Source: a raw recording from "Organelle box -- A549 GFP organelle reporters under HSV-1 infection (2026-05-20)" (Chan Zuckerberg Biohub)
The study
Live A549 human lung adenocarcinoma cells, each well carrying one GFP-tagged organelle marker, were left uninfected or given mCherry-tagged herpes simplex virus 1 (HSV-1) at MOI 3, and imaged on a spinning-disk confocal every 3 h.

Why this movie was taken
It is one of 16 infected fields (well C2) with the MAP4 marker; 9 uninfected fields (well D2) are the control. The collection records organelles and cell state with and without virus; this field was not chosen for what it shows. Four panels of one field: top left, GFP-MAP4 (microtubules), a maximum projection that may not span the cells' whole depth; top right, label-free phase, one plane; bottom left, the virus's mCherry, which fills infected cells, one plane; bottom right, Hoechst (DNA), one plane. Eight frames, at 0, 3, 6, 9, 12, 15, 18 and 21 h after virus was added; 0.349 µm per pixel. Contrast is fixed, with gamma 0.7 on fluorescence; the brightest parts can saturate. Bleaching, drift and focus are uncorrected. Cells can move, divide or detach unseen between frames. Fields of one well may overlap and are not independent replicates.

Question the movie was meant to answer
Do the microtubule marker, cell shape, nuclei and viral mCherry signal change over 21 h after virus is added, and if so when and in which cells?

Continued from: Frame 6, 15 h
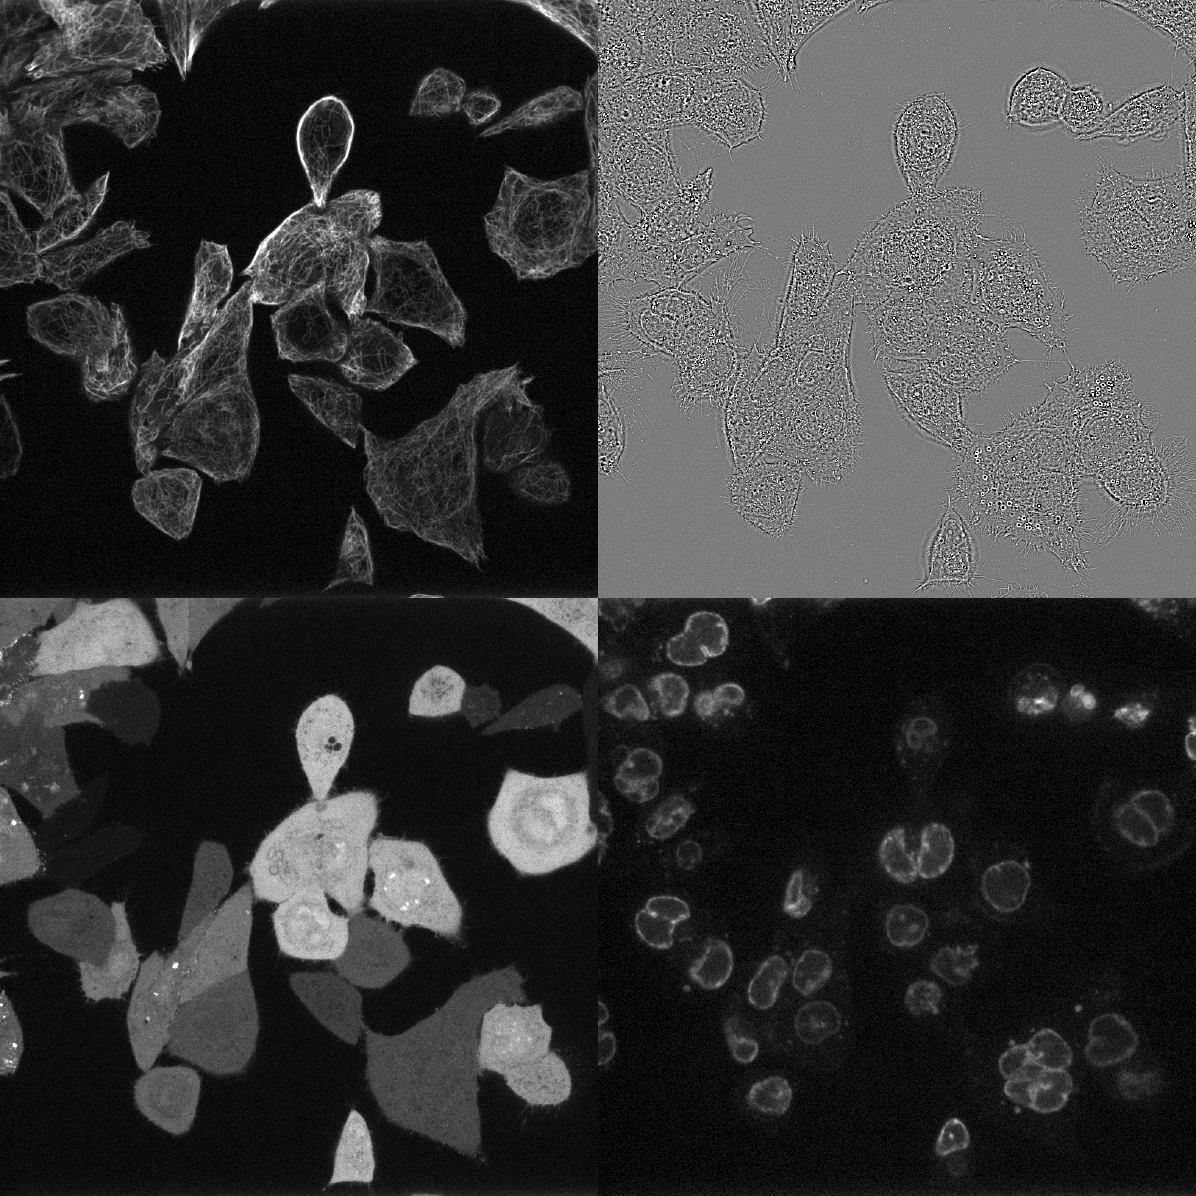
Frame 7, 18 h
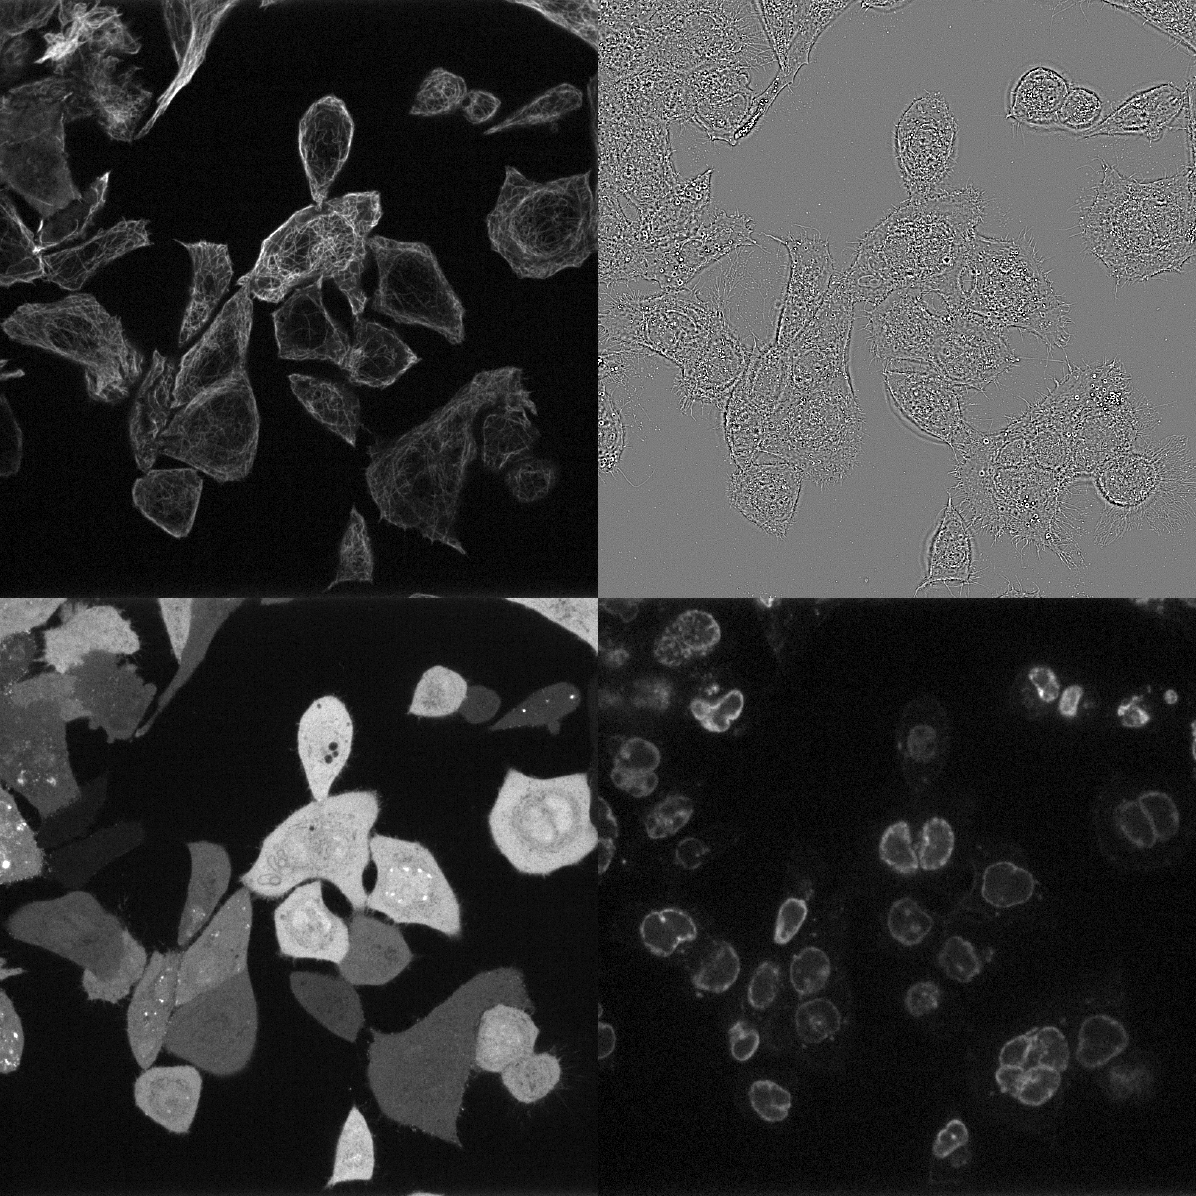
Infection is shifting from spreading through the field to remodelling the cells it has reached: mCherry changes modestly overall. It still rises strongly in the cell below the left-central group and by about a tenth or more in the small bright, upper central and teardrop cells, is steady in the right-hand cell, and slips in the contracting lower-right pair.

The upper-left island changes most. Its bright cell contracts to a ragged outline with MAP4 compacted into thick, tangled bundles, while a neighbour below shows hazy MAP4 with few resolved filaments, possibly from microtubule loss or MAP4 release. Nearby nuclei turn speckled or strongly condensed, suggesting advanced chromatin damage, though focus may contribute. The lower-right pair rounds further, leaving retraction fibres, as adhesion probably weakens.

The two very dim left-side cells, both faintly mCherry-positive, now part ways: the one touching the hazy cell loses most interior filaments, leaving haze and a bright margin, while the other keeps its array. Microtubule loss therefore does not require a strong reporter signal. The upper central cell keeps a coarse, bundled network, and the teardrop cell keeps its tail.

A widening cleft between the upper central cell and the small bright cell below argues against their fusion. The upper-right cell, suspected of dying, still retains mCherry, so it has not visibly lysed.

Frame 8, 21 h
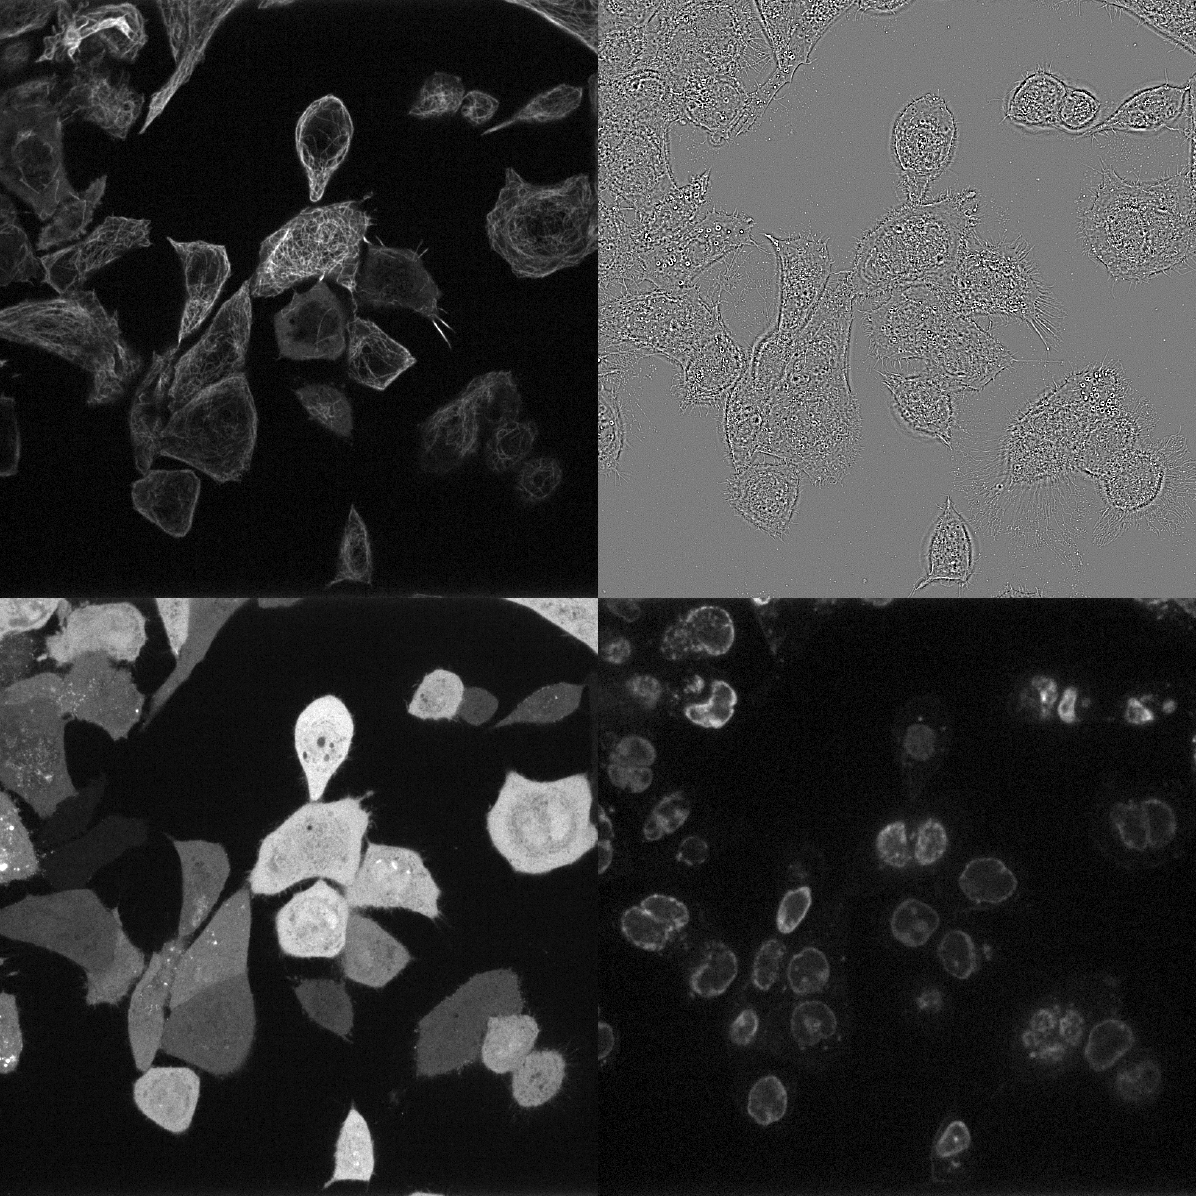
Infection is now mainly expressed as loss of adhesion and microtubule order, with little new spread: mean mCherry across the field is unchanged since 18 h.

The large multinucleate cell contracts most, leaving a broad fringe of retraction fibres as its nuclei crowd and blur, probably partly because the thickened cell shifts them from focus. The right central cell also retracts; its MAP4 filaments give way to haze, with bright spikes at its trailing edge, suggesting microtubule disassembly or MAP4 release. The small bright cell below the upper central cell becomes similarly hazy, and so does the dim spindle cell beneath it as it shrinks. All four retain mCherry, so none has visibly lysed.

Reporter level still does not predict the outcome: the dim multinucleate and spindle cells contract, while the bright teardrop and upper central cells keep thick bundles or mesh, although the latter withdraws its lower extension. Of the two very dim left-side cells, one has lost nearly all its filaments to haze and the other keeps a clear array. Timing, viral dose or host state could explain this.

The hazy upper-left cell again shows a few perinuclear filaments within persistent haze, so its microtubule loss was incomplete or partly reversible.

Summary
HSV-1 turns these A549 cells from spread epithelial cells with dense microtubules into virus-expressing cells, and many of them later retract. From other work, capsids use microtubules to reach the nucleus, where viral transcription and genome replication begin.

At 0 h no mCherry is detectable, and many MAP4 arrays converge near the nucleus. By 3 h three cells clearly express the reporter and four more are just above background; by 6 h about fifteen express it, and by 12 h mCherry covers over nine-tenths of the cell area. Early cells slow after 12 h, some to a plateau, while the isolated cell and late starters keep rising. As infection proceeds, Hoechst retreats to a nuclear rim around a cleared interior, probably as replication compartments displace host chromatin, as seen in other HSV-1-infected cells [PMC6832731]. Microtubules thin centrally and become marginal or curved, although some arrays recover.

From 15 to 21 h adhesion weakens: the lower-right pair, then the large multinucleate cell, contract and leave retraction fibres. MAP4 becomes hazy in several cells, dim and bright, yet thick bundles persist in others. In other work ICP0 bundles and then disperses microtubules [PMC2882321], a possible cause not tested here. The contracted cells keep their mCherry, so they have not visibly lysed.

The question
Mostly yes. Viral mCherry clearly changes: it is absent at 0 h, first visible at 3 h, widespread by 12 h, and unequal between cells throughout. Nuclei also clearly change, with rims in the earliest expressers by 6 h and in many later ones by 12 h. MAP4 changes from 3 h in the two central expressers, but its loss is uneven and sometimes reversible. Cell shape changes in two phases: early rounding, mostly in cells with little or no mCherry (3–6 h), and late contraction (15–21 h).

Four uninfected fields support a viral cause for most of this: their mCherry stays at background, their nuclei keep a filled interior, cells go on dividing and they close the gaps between islands, whereas here no mitotic plate is seen and the gaps stay open. A second infected field shows the same course. The control MAP4 is too often out of focus to separate bleaching from real dimming, and the wells started at different densities. One field cannot give rates.

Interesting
1. The right-hand cell loses its converging microtubules between 6 and 9 h but stays spread; from 12 h its interior refills, with curved filaments encircling its nuclei through 21 h. Infection may shift microtubule organisation away from the centrosome. I am moderately confident of the rearrangement and less sure of its cause. Co-imaging pericentrin and EB1, with nocodazole washout, would locate the growth sites.

2. Several rounded cells with no detectable mCherry at 6 h respread by 9–15 h and then switch on the reporter late; some reach moderate levels and others stay dim. They may have delayed infection, or rounded from transient stress. I am fairly sure of the respreading, though identities are uncertain across 3 h gaps. UV-inactivated virus and viral-genome FISH would separate these.

3. Weak reporter does not mean weak effect: the large multinucleate cell shows nuclear rims at 12 h despite weak mCherry, then contracts, and one very dim left-side cell loses its filaments by 18 h. A large volume may dilute the reporter, or its expression may lag behind replication. I am confident of the mismatch. The large cell's nuclei already lay clustered at 0 h, so virus-driven fusion need not explain them all and remains unproven. ICP8 staining, volume-integrated mCherry and two-dye fusion assays would test this.

